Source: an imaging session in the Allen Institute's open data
# Active at the wrong moments: a motor cortex neuron in a session without learning

For under nine minutes, one neuron in a mouse's motor cortex could pull a water spout towards the mouth. The neuron was very active, but its strongest activity mostly came when it could earn nothing. It rose while the mouse licked and, early in the session, burst as the spout was taken away. After the task was made harder it did not even hold its earlier level. It sank into long lulls together with its neighbours, and those neighbours, which had no hold on the spout, told success from failure on about 20 of 24 trials.

The session shows what one upper-layer motor circuit did when a reward rule had been attached to it and had not taken hold. Its cells kept following the animal's movements, the events near its face and, probably, its level of arousal.

## The circuit and the task

Layer 2/3 of motor cortex is a network of interconnected excitatory and inhibitory neurons. It receives input from sensory cortex and thalamus and feeds the deeper cells that send commands out of the cortex. A brain-computer interface lets an experimenter choose one of these neurons, the conditioned neuron, and make reward depend on it alone. In a published version of this task, conditioned neurons roughly doubled their activity within 40 trials, while most surrounding cells changed little (Daie and colleagues, 2026, bioRxiv preprint).

Here 22 hand-picked cells were imaged 58 times a second, 120 µm deep in the primary motor cortex of a nine-month-old female mouse. Her earlier training is not recorded. The cells belong to the lineage marked by the glutamate transporter gene Slc17a6 (VGLUT2), so they are presumably excitatory. This mouse line gives them both a calcium indicator, XCaMP-G, and a light-gated channel, ChRmine. No deliberate light stimulation was recorded.

After a 104-second recording at rest came 40 complete trials. A tone opened each trial, and the spout then advanced at a speed set by how far the conditioned neuron's fluorescence exceeded a threshold. It had 10 seconds to cover 7 mm, and licks registered only over the last millimetre. If it arrived, the mouse had 2 seconds to lick and release the water. The spout was later withdrawn, and the next tone followed within a second. After an arrival, withdrawal waited until the neuron was briefly quiet. After a time-out it ran on a fixed timer.

Activity below is fluorescence as a percentage above each cell's baseline, and rises are on that same scale. The "core" means the six cells most closely correlated with the rest of the population during the rest recording. The conditioned neuron was not one of them.

## The neuron's ongoing activity was enough at first, and then it fell

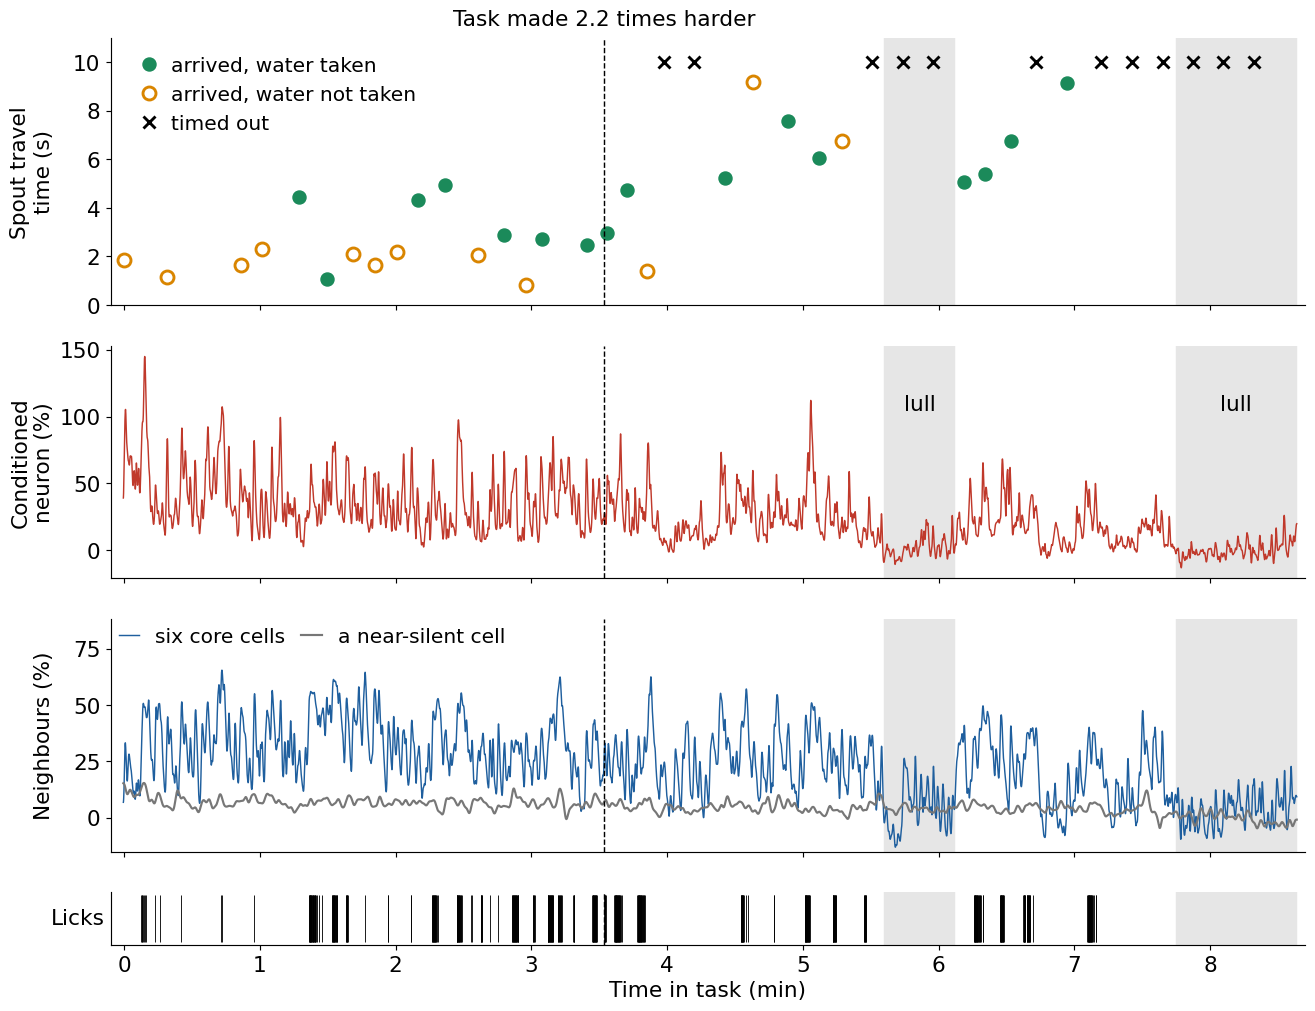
The conditioned neuron brought the spout in on all of the first 16 trials, in a median of 2.1 seconds. That looks like skill, but the neuron was above threshold 87% of the time in this period, whether or not a trial was running. Trials begun at random moments would have taken 2.0 seconds. Even its weaker activity at rest (23%, against 37% in this period) would have delivered the spout from 95% of starting points, in a median of 3.4 seconds.

Just before trial 17 the rule changed, so that the same movement needed 2.2 times as much activity above the threshold. The spout arrived on only 12 of the remaining 24 trials, and on none of the last six. Resting activity would have done about as well, succeeding 43 to 61% of the time depending on how much of the rest period is counted.

The neuron needed only to hold its level. Its activity from the first 16 trials would have met the harder rule every time, in about 4 seconds. Instead it declined. In the 1.4 seconds after the tone it averaged 32.5% on trials 2 to 16, 21.8% on trials 17 to 34 and 2.9% on the last six. Five of the 12 failures needed both the weaker neuron and the harder rule. The other seven would have failed under the easy one too.

Its style of driving the spout also differed from that of the published neurons, whose bursts produced most of the travel in the final second. On the successful hard trials here, the final second supplied a median of 21%. The spout crept in on a raised background of activity, which the neuron probably owed to input shared with its neighbours.

## The neuron's fastest successes went unrewarded

The mouse collected water on only 16 of the 28 arrivals, and the ones she missed were mostly the quick ones. Collected arrivals had taken a median of 4.8 seconds and uncollected ones 2.0 seconds (p = 0.008). Of the 11 arrivals faster than 2.4 seconds, one earned water. Of the 17 slower ones, 15 did. The difference held within the easy trials alone, but weakened (p = 0.07) without the session's first four trials, which were all fast and all uncollected.

In effect, the circuit was paid more often for moderate activity than for strong activity: the neuron averaged 25% during collected approaches and 41% during uncollected ones. A plausible reason is that the fast arrivals were accidents, which the mouse was not ready for. On 9 of the 12 missed arrivals she licked after the chance had passed. If reward strengthens whichever inputs have just driven the cell, the inputs that drove it best were seldom strengthened. That is a guess about why learning failed, and it has competitors. The session was short, and the signal controlling the spout stalled for at least 14% of the time, loosening the link between the neuron and its consequences.

## Failure was a state shared by most of the neighbourhood

The conditioned neuron did not fail alone. During the hard trials, the other 21 cells averaged 22% just after the tone on trials that would succeed and 12% on trials that would time out. Their level alone predicted the outcome of 20 to 22 of the 24 trials, depending on the time window, when each trial was predicted from the others. Trial number alone predicted 15. Activity before the tone was a weak guide, predicting 17, no better than assuming that the previous outcome would repeat.

The two longest lulls, shaded in the first figure, show this most clearly, and two more of about 15 seconds lay between them. In the first, about 30 seconds long, 17 of the 22 cells fell by more than 5%. The conditioned neuron went from 29% to 2% and the core from 28% to 4%. Then both recovered, to 28% and 29%, and three rewarded trials followed in a row. The other long lull filled the last 53 seconds and had not lifted when the recording ended.

Fading of the indicator cannot explain a fall that reverses, and a near-silent cell in the same field stayed between 3 and 5% before, during and after the first lull. That cell did dim by 7% over the session, but making up such a loss in the conditioned neuron would have rescued only one or two failed trials. Nor was the image simply displaced: with the brain in the same position outside the two long lulls, the core averaged 22%.

The likely mechanism is a drop in the common drive that accompanies alertness and movement. The brain itself lay still. Along the axis in which licking moves it, it was off its starting position for 2% of the time in these lulls and 70% otherwise. Mice are known to slip in and out of disengaged states that track pupil size and movement (Hulsey and colleagues, 2024, Cell Reports). Pupil and body movement were not available here, and the spout was out of the tongue's reach during the lulls, so this remains an inference. Cause could also run both ways: a quiet neuron means a slow spout, which gives the animal less to attend to. Nor was an active neighbourhood sufficient. One late surge lifted the core to 28% for ten seconds, and the trial still timed out.

## The neuron burst as the spout left

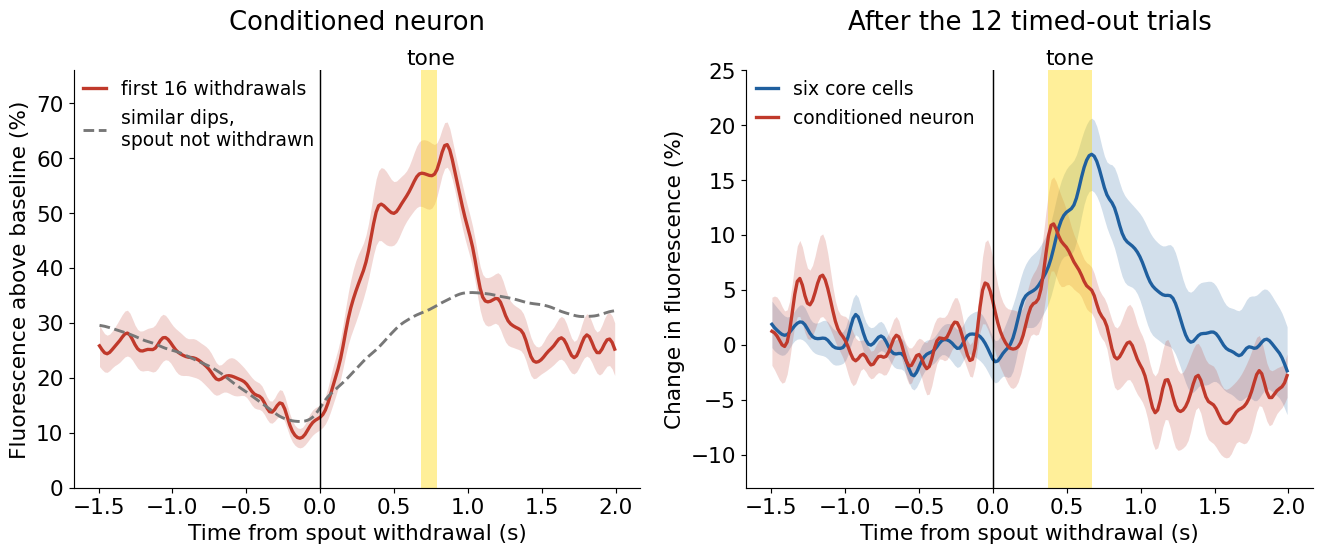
The conditioned neuron's most dependable early response started before the trial began. Over the first 16 withdrawals it rose every time, from an average of 12% just before the spout moved to 51% about half a second later. It was halfway to its peak at 0.26 seconds, whereas the tone came at 0.75 seconds. It peaked at 63% just after the tone and was back near its usual level by about 1.3 seconds. Roughly half of the burst was therefore spent before the spout was allowed to advance, and larger bursts did not reliably shorten the next trial.

Part of this rise is built into the task. Withdrawal waited for a dip in the neuron, and a dip is naturally followed by recovery. But equally deep dips at other moments recovered by only about 16%, against 40% when the spout withdrew (p < 0.001). Brain motion did not account for the response either.

The burst did not last through the session. It shrank to 12% after the successful hard trials, partly because the harder rule accepted shallower dips. It was not statistically reliable after time-outs, when the spout had less far to retreat.

Other cells shared the response. Across all withdrawals, 14 of the 22 rose, or 6 if the comparison is with a period before the dip. After time-outs, where no dip was required, the core rose by 12% (p = 0.002). It still rose by 13% on the last five, four of them inside the final lull, so the circuit continued to register the start of each trial. These later responses could belong to the tone as much as to the withdrawal, since only an unreliable 4% came before it.

A retreating spout makes noise and may brush the whiskers, and motor cortex receives strong input from touch areas. The burst could be a sensory response, or could accompany a twitch or an attempt to follow the spout. Either way, the neuron had an input able to drive it hard, arriving about half a second too early to be fully useful.

## The core rose just before the tongue touched, water or not

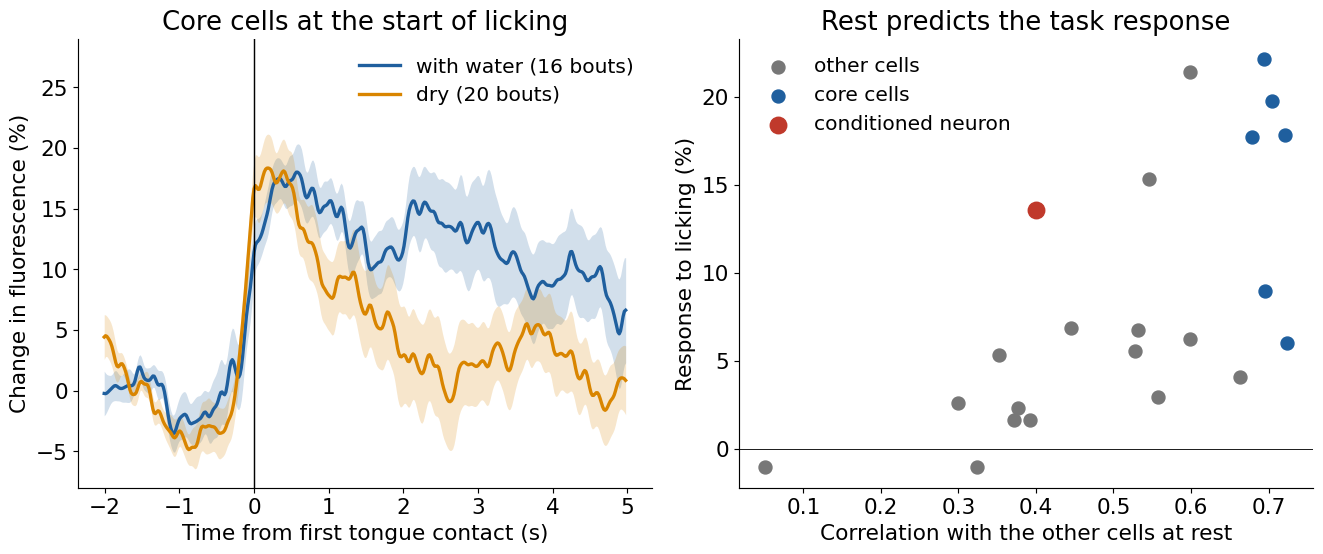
Licking recruited most of the cells. In the first second of the 36 licking bouts, 18 of the 22 cells rose significantly, the core by 15% and the conditioned neuron by 14%. The conditioned neuron was more active in the two seconds after water was released (44%) than during the approach that had earned it (25%). This held on 14 of the 16 rewarded trials.

The rise did not need water. The core gained 16% in the first second of rewarded bouts and 15% in dry ones, although the typical dry bout was only two contacts. The two kinds of bout separated later. Between one and three seconds the core held at 13% with water and fell to 4% without. Drinking lasted a median of 2.7 seconds, so continued licking could explain the difference, although a reward signal is not ruled out.

The core reached half its peak 0.10 seconds before the first contact (95% interval, 0.05 to 0.14 seconds). There was no long ramp: the rise began only in the last quarter of a second or so. One strongly responding cell came distinctly later, reaching half its peak 0.21 seconds after contact, and three weaker ones also followed the touch. Since the jaw and tongue must move before they touch anything, the core's short lead fits activity that accompanies the start of movement better than it fits advance planning. The late cells may be receiving feedback from the movement. Movement signals are known to be widespread and especially strong in motor regions (Wang and colleagues, 2025, Nature Neuroscience).

Licking also shifted the brain by 1 to 2 µm, which can alter fluorescence. Discounting everything that tracked these shifts left fewer than half of the cells significant, a core response of 10% and a conditioned neuron response of 6%. That probably removes real activity too, but the lick response is less secure than the conditioned neuron's withdrawal burst, which the same discount left untouched.

## Rest already showed which cells would take part

The task revealed little new organisation. With slow drifts set aside, the pattern of correlations among the 231 cell pairs was much the same at rest and in the task, which began eight minutes later (r = 0.82). One shared fluctuation carried about a third of the variation in both, 35% and 33%. The more closely a cell followed the population at rest, the more it later responded to licking (rank correlation 0.73, right panel above) and to withdrawal (0.71). Twelve cells responded to both events. These cells look less like detectors of particular events than like members of one group, which several events can rouse.

Six cells changed by less than 3% at both events, and two of them had no significant response to either. Those two were not silent. They reached peaks of 56% and 64% at times of their own, and were essentially uncorrelated with the core during the task. No cell was significantly suppressed in the first second of licking or across withdrawals, although a calcium signal reveals little inhibition in a cell that is already quiet. There were hints in the two independent cells, which dipped by about 4%, one after the tone and the other briefly as licking began.

Stable wiring and common input are the natural explanation for a pattern that carries over from rest to task. Some of it could be stray light from the surrounding mesh of axons and dendrites, which was not subtracted. Thalamic neurons also express VGLUT2, so that mesh may include labelled thalamic axons. A uniform glow cannot be the whole story, since neighbours differed more than tenfold in response size and by 0.3 seconds in timing. Uneven contamination remains possible.

## The chosen cell brightened when imaging began

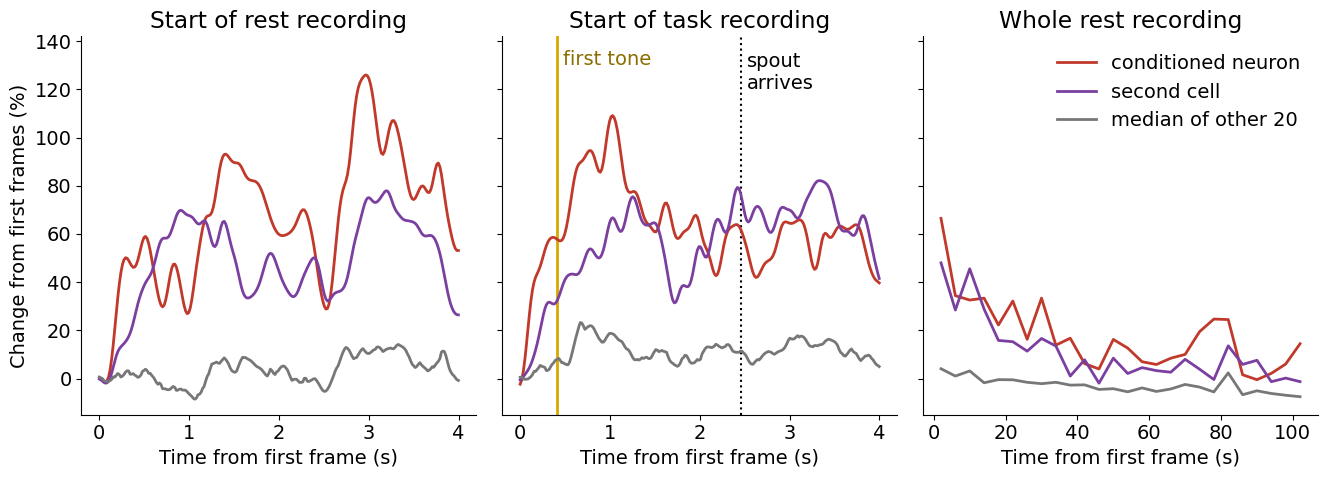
The conditioned neuron also responded to the start of imaging. In both recordings it began near baseline and brightened by about half within 0.4 seconds, before any tone. Over the first ten seconds it averaged 46% above its first frames at rest and 63% in the task, where those seconds also held the first trial and the first licks. One other cell did likewise, at 40% and 54%. These two ranked first and second among the 22 both times, while the median of the others rose by only 3% and 15%. At rest, the effect wore off over about 40 seconds.

One candidate cause is the imaging laser opening ChRmine. Imaging at the wavelength used here, 920 nm, is known to weakly activate and desensitise a related tool, C1V1, although ChRmine may be less prone to desensitisation (Russell and colleagues, 2026, Neurophotonics). The other candidate is a startle at the sound of the scanner. Both cells also rose with licking and with the early withdrawals, the second by about 7%, so general alerting is just as plausible, and two onsets cannot settle the matter. If light was responsible, some of the activity that made this neuron look like a good choice was supplied by the microscope.

## What this session adds

In this one mouse, the conditioned neuron's output reflected a slow state shared with its neighbours, a burst at spout withdrawal and a rise with licking. None of these grew into control of the spout. Perfect early performance came from an active cell under an easy rule, and later failure came from lulls across the local network, made more costly by a harder rule.

Forty trials and 16 rewards do not show that this neuron, or its cell type, cannot learn. They do suggest two conditions that learning may need: the surrounding network has to stay active enough to produce candidate bursts, and the animal has to collect the reward when a good one occurs.

